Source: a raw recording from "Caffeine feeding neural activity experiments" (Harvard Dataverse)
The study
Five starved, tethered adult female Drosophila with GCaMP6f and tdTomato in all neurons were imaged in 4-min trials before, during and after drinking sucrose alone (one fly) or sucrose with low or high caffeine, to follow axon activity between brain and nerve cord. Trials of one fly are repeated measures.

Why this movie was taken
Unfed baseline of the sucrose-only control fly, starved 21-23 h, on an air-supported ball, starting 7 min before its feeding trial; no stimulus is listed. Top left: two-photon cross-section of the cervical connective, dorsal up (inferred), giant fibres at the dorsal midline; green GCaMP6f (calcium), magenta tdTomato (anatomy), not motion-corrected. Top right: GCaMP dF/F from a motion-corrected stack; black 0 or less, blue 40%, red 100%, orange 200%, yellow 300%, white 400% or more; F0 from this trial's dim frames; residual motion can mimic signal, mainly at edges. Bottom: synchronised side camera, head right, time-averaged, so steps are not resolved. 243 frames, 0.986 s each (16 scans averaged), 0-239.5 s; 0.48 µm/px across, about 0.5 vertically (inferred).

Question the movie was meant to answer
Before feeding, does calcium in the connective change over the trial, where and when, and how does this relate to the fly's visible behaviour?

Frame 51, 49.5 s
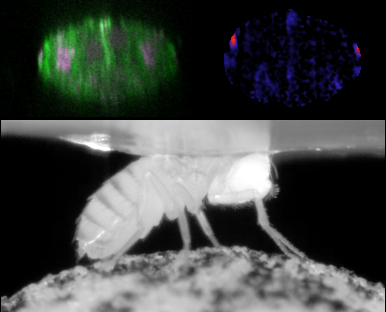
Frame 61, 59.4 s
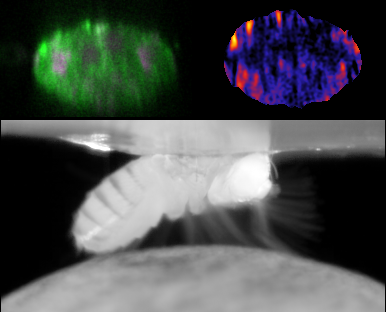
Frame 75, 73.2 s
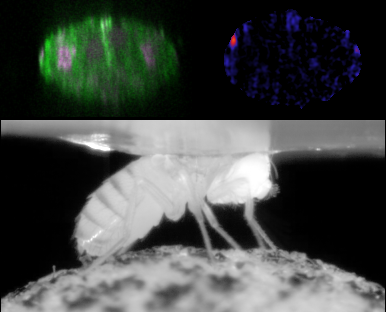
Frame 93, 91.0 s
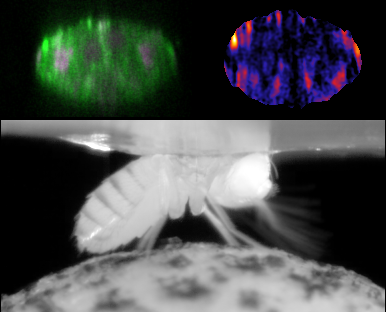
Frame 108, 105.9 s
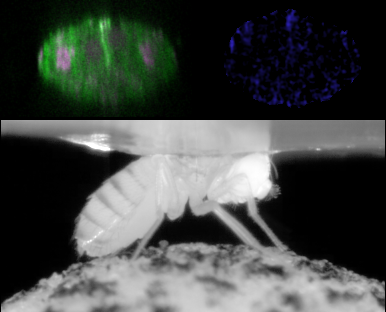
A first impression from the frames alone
Dorsolateral axons stay calcium-loaded for seconds after the legs are planted, while ventral axons empty within about a second. Seen in frames: at 47.5, 73.2, 157.4 and 170.2 s the legs are planted or nearly so, and dorsolateral spots remain at about 100-300% when most ventral bundles are back near reference. My notes measured about one third (ventral) against two thirds (strongest dorsolateral) kept one second after eight stops or slowdowns. Inference: dorsolateral traffic may hold a lingering motor or arousal state, or report remaining foreleg movement. A fall within 2 s after 174.2 s, against about 5 s after 157.4 s, argues that indicator decay alone does not set the rate. The background does not describe two off-rates across the section.

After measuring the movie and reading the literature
Lateral-edge neck axons fade slower after walking stops
In two tethered flies that stopped walking, a mirror-image pair of axon bundles at the side edges of the neck connective stayed calcium-bright longer than most lower bundles, but these one-second averages cannot tell lingering nerve activity from slow calcium clearance.

What could not be settled comes first. Whether lateral axons keep firing after the legs stop needs unclipped 16-Hz traces and a measured decay kernel per axon; neither is available. The nearest test possible came out undecided: one fixed rate for the lateral pair is rejected only if noise is as low as at rest, not if it is doubled, and the left-right co-variation I first relied on vanishes when two of 13 transitions are removed.

What is seen is narrower. When this starved fly stops with every leg planted (frame 49), two mirror-placed bundles at the lateral edges decline over about five seconds, keeping about 0.6 each second, while ventral vL1 falls from 0.68 to 0.18 in one bin. Over nine stops the lateral pair outlasts three ventral regions in 9/9, 8/9 and 8/9; the fourth, 7/9, is not significant. In a second unfed fly it does so in 6/6 stops for all three ventral regions, though forelegs were still moving at the start of all six. Nineteen minutes after feeding, the first fly gives 5/5, 4/5, 3/5 and 1/5, none significant. Claims are limited to these bundles in two flies.

The original boundary is wrong. A second dorsolateral spot, as bright, loses two thirds within the first still second, and in fly 2 lateral edges outlast its counterpart in only 2/6 stops. The dorsal midline, near the giant fibres, is slower than the lateral pair in 8/9. Regression coefficients of lateral and some ventral bundles overlap.

Could processing have made it? Motion alone is unlikely: raw green fades in place while tdTomato is nearly steady. One-second averaging matters more. Comparing only the second with the first still bin, which removes the moment of stopping, leaves lateral ahead in 6-7 of 9, significant for two of four ventral regions. Clipping at zero, drifting F0 and a defocused frame add uncertainty.

Ordinary bundle-specific calcium and indicator clearance, with some difference in how drive switches off, is now my leading explanation. Forelegs contribute: in fly 2 the edges plateau while only forelegs move. Fly 2 also shows one slow and one fast fall of the same edges, which keeps residual firing alive at about 0.2. Arousal is untested.

In the passages read, the source paper gives no fall rates after walking. The nearest work places rest-encoding descending axons near the giant fibres and at the lateral extremities and warns of spill-over from ~1-s decay. What remains new is a modest description of unequal fall rates.

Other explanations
1. Residual firing in the lateral pair after movement ends (about 0.2). For: the fly 2 contrast above; main retention 0.24-0.65. Against: a check, fixed rate not rejected at realistic noise; co-variation depends on two transitions.
2. Foreleg movement alone (about 0.1). For: fly 2 frames 152-155, left edge 1.66, 1.70, 1.54, 1.14 with forelegs moving and ball still, while vM falls 0.37 to 0.14 by frame 154. Against: main frame 49, legs planted; retention does not correlate with haze (p=0.91) or body motion (p=0.45), n=13.
3. Measurement: 1-s averaging, clipping at zero, F0 drift, residual motion or edge registration as the whole effect (about 0.1). For: contrast shrinks in the stop-phase-independent test; frame 211 is defocused. Against: raw green fades in place with steady tdTomato; mirror-symmetric; repeats in a second fly.
4. Brightness or saturation: unlikely, since dlL2 is as bright and falls faster at frame 49, and the right edge does not clip.
5. Arousal state, as proposed: no independent measure, untested.

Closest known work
Nearest: PMC9605690 (opened, passages), descending-neuron imaging in the same cross-section. Same: rest-encoding axons near the giant fibres and at the lateral extremities, matching the slow positions here; walking axons dorsal; warning that ~1-s GCaMP6s decay spills into the next behaviour. Differs: descending axons only, and no bundle-by-bundle fall rate in the passages read. What is left as new: a description that lateral-edge bundles fall more slowly than most ventral ones after stops, in two flies.
PMC10076225 (opened, passages): ascending axons encode walking and rest; kernels fitted for best variance; ~1-s decay given as a limit.
PMC9411199 (opened, passages): source; sustained giant-fibre activity in caffeine waves only.
PMC6197219 (opened, passages): connective imaging; paired axons correlate; decay half-time ~1 s.
PMC10168698 (opened, passages): brain activity follows walk; no connective.
PMC4393157 (opened, passages): descending dopaminergic spiking with leg movement; no calcium off-rates.
PMC11446846 (abstract only): halting circuits.

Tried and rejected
- Dorsolateral versus ventral as the dividing line: rejected (dlL2 fast at frame 49; fly 2 lateral > dlL2 in only 2/6).
- Variable rate as proof of residual firing: tested and withdrawn. Excluding foreleg and defocused transitions (n=8), left retention spans only 0.42-0.61, fixed rate p=0.02 at noise 0.03 and p=0.75 at 0.06; left-right r=0.38, p=0.36.
- Raw green peak for decay constants: rejected, left spot clips during walking.
- Still-transition map across all movies: crashed for lack of stops.
- Strict still criterion: no cases in fly 2 or the 41-min trial, two in the 19-min trial, so stops were redefined by ball only; forelegs still move at many of those, including all six in fly 2.
- Correlation of retention with haze, body motion, amplitude: none significant, n=13.
- Reader's 174.2 s versus 157.4 s comparison: confounded, forelegs move again at frame 161 (haze 0.53) and the later bout is shorter and smaller.
- Cannot be run here: unclipped 16-Hz traces, leg tracking, deconvolution with a measured kernel, cell identity.

